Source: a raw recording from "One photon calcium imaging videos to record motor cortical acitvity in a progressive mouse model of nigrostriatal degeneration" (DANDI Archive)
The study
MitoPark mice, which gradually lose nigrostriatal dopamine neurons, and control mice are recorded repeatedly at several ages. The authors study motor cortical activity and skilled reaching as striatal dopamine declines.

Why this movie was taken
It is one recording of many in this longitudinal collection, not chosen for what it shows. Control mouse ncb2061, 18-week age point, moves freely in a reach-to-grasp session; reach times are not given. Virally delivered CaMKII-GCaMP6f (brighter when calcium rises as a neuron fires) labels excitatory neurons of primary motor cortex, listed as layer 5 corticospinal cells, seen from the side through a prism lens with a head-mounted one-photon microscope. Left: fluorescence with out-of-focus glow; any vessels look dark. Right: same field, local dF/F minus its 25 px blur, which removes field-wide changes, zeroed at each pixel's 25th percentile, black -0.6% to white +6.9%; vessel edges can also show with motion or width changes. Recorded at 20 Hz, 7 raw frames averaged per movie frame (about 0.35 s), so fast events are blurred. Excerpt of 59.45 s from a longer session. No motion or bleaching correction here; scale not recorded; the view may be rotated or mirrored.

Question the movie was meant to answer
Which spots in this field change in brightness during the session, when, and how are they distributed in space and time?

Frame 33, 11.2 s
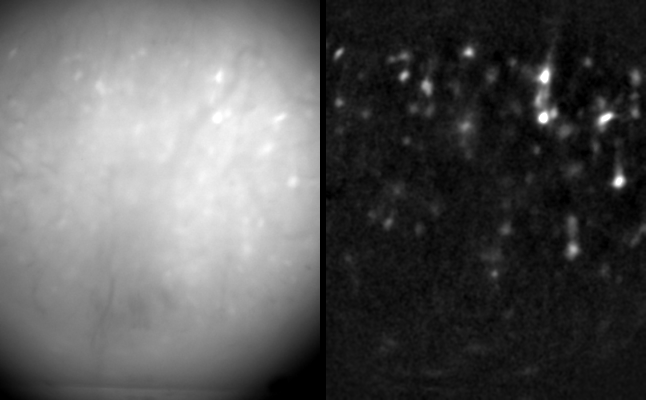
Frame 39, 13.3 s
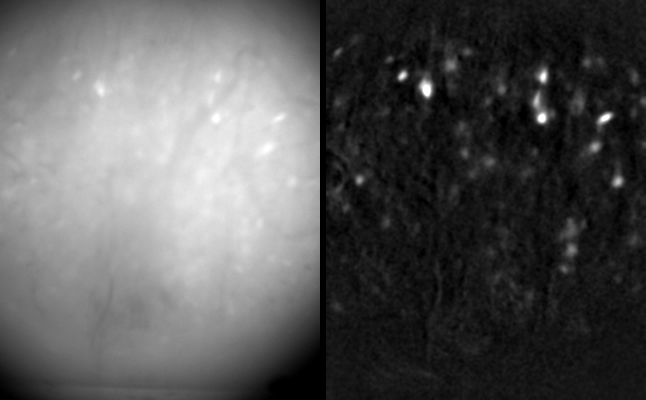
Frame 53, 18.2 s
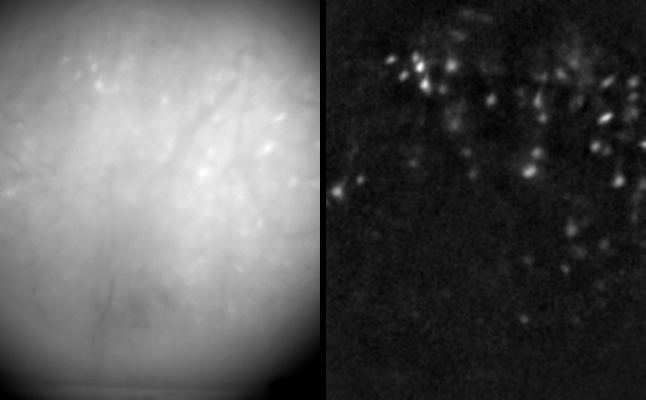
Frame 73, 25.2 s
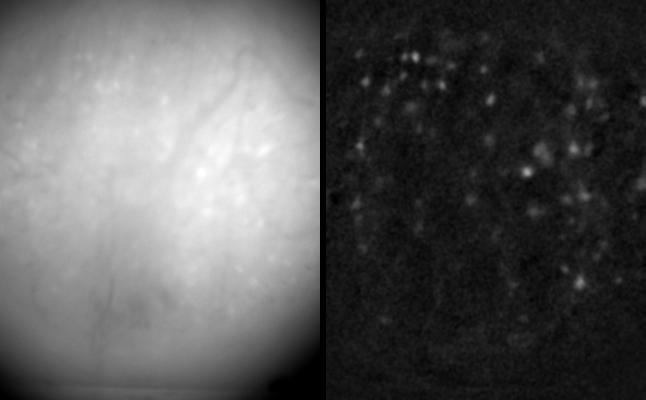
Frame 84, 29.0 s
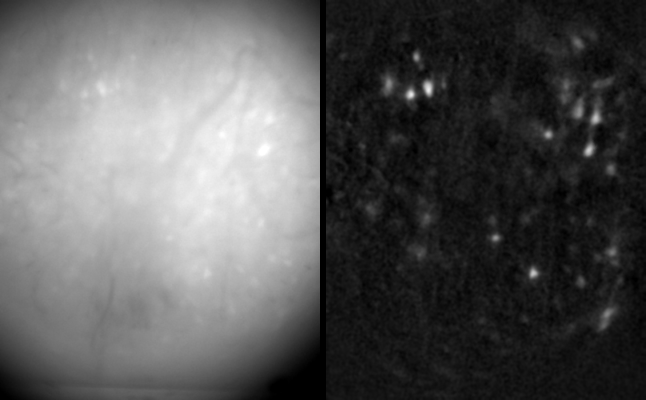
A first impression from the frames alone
Two co-active neurons later return separately, each in a different ensemble. Seen by eye across sheets: the pair is bright together at 10.1-13.3 s. A soma at the upper member's position, with a process of the same tilt, is bright at 38.1-42.3 s as the gap ensemble's member nearest the denser group, while the lower position is not bright. The lower position is bright at 56.0-57.7 s without the upper. The notes treat these as different actors. Inference: each neuron may take part in several combinations, so co-activity in one bout does not define a fixed pair. This would fit mixed inputs or different movement phases, but is based on one bout of each kind.

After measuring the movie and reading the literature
Two paired motor cortex neurons later fire separately
Two nearby motor cortex cells that light up together early in a one-minute recording later light up one at a time, as do both members of 38 of the 119 nearby pairs with strong joint firing in that recording, so this is real but commonplace, and its cause is untested.

No reach times accompany this clip, so whether the events follow movement phase or different inputs is untested. What can be checked is one pair of cells, with one clear bout of each kind.

Two cell bodies about 41 pixels apart flash together at 10-13 s. The upper returns alone at 38-42 s and the lower alone near 56 s. After registration (shifts at most 0.75 px) their centres agree within half a pixel between bouts. Footprints match (r 0.86-0.99) in the activity panel and in raw fluorescence, and so does the upper cell's process (0.94). When one is bright the other is at noise level, at most about 4% of its own peak, without background blurring that could hide it. A three-soma fit agrees. NMF separated the cells only at higher rank. One-photon projection could still stack another cell in depth. Averaging to 0.35 s blurs firing order but cannot create a dissociation lasting seconds. The 59 s excerpt from a longer session leaves only two to four events per cell.

The claim of different ensembles is weaker. The upper cell's solo bout shares few companions with the joint bout (2, 4.8 expected). The lower cell's shares more than expected (6, 2.8 expected, uncorrected), so at most one of the two members joined a new group.

The behaviour is common. In this movie 38 of 119 near pairs with a strong joint event also show each member firing cleanly alone; in the five other movies 142 of 506 do, in both control and MitoPark mice.

Is it chance? For this pair alone, chance is not excluded: 5.3% of shifts match its two joint events, and it was picked by eye. For the field, pure independence is too simple. Companions recur slightly more than shifted traces predict (0.089 versus 0.077, upper limit 0.083), at two of three thresholds here and in three of five other movies at the main threshold. Common arousal, movement or glow would do this as well as ensembles. The raw number of joint-and-solo pairs (2,067 versus about 2,070) looks like chance, but that count also missed planted fixed groups, so it is uninformative. The recurrence measure detects planted groups but cannot tell fixed from shared membership.

The reader's logic, that joint firing in one bout does not define a fixed pair, holds. The mechanism is unsupported rather than refuted. The nearest work opened counts neurons shared among stable ensembles in visual cortex, and the source paper describes heterogeneous corticospinal activity and timing clusters. What remains is a single, well-verified example of a known behaviour.

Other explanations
1) Each neuron belongs to several structured, movement-linked ensembles (reader's inference), about 30%. For: weak partner recurrence above chance in this movie at two of three thresholds, and at threshold 30 in 3 of 5 others (2061 at 14 weeks, 2691, 2066 MitoPark; not 2746 or 2769 MitoPark); planted groups with each cell in two groups also raise this measure (0.214 versus upper limit 0.149), but so do planted fixed groups (0.128 versus 0.110), so it does not separate the two. Field-wide arousal, movement or shared glow would raise it too. Against: one bout of each kind; L's solo bout shares partners with the joint bout; gone at threshold 45 in this movie.
2) Different neurons stacked in depth in the later bouts, about 5%. Against: centroids within 0.5 px, matching footprints and process. One-photon imaging cannot exclude it.
3) One cell's soma and dendrite, or mid's dendrite bleeding into U and L, about 3% for the main bout. Against: each reaches full brightness alone and mid is near zero then (0.10, -0.12). It may explain part of U's 4.9 s signal.
4) Partner hidden by background subtraction or motion, about 2%. Against: flat raw fluorescence, shifts at most 0.75 px.

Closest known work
Nearest opened: PMC8376248 (passages): in layer 2/3 visual cortex fewer than 20% of neurons belonged to more than one stable ensemble. Same idea, one neuron in several ensembles; differs in area, layer, formal detection and timescale of days. What is left as new here is only one example pair in deep motor cortex within a minute.
PMC13252005 (passages opened): same dataset; heterogeneous, dynamic CSp activity, clusters and pairwise correlations, but no pair example.
PMC6757377 (passages opened): mouse corticospinal neurons form two functional modules by spinal target; stresses segregation, not sharing.
PMC10175564 (passages opened): corticospinal activity and pairwise correlation across learning; no pair switching in the passages read.
PMC13331482 (search result only): overlapping, intermingled subpopulations in sensorimotor cortex during reach-to-grasp; layer 2/3, trial-averaged.

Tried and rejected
Rejected: drift, background-subtraction masking, single soma-plus-dendrite. Unconstrained NMF mixed the somata at k=6 and 8 (U's joint-bout weight only 0.26-0.29) and separated them at k=10 (1.0 and 0.85); this disagreement is rank-dependent, and the template fit was used instead. Withdrawn from the first version: that activity is largely independent and matches chance throughout. Repeated joint firing (two or more joint events plus solos) at threshold 30 exceeds shifts in 3 of 5 other movies (916, 156, 231; upper limits 894-897, 131-132, 207-209) and is within limits in the other 2 and in main (313). Joint-plus-solo counts are below the null range in 2 of 5 others (1,282 and 3,067; lower limits 1,340 and 3,275) at 30; at 45 they exceed it in main (617 versus 577) and in 2066 MitoPark (214 versus 211). The measure gives no consistent direction. Pair-level shifts have little power (a planted coupled pair with 3 events: median P=0.035). Matching the pair to 14 weeks failed. First script failed.

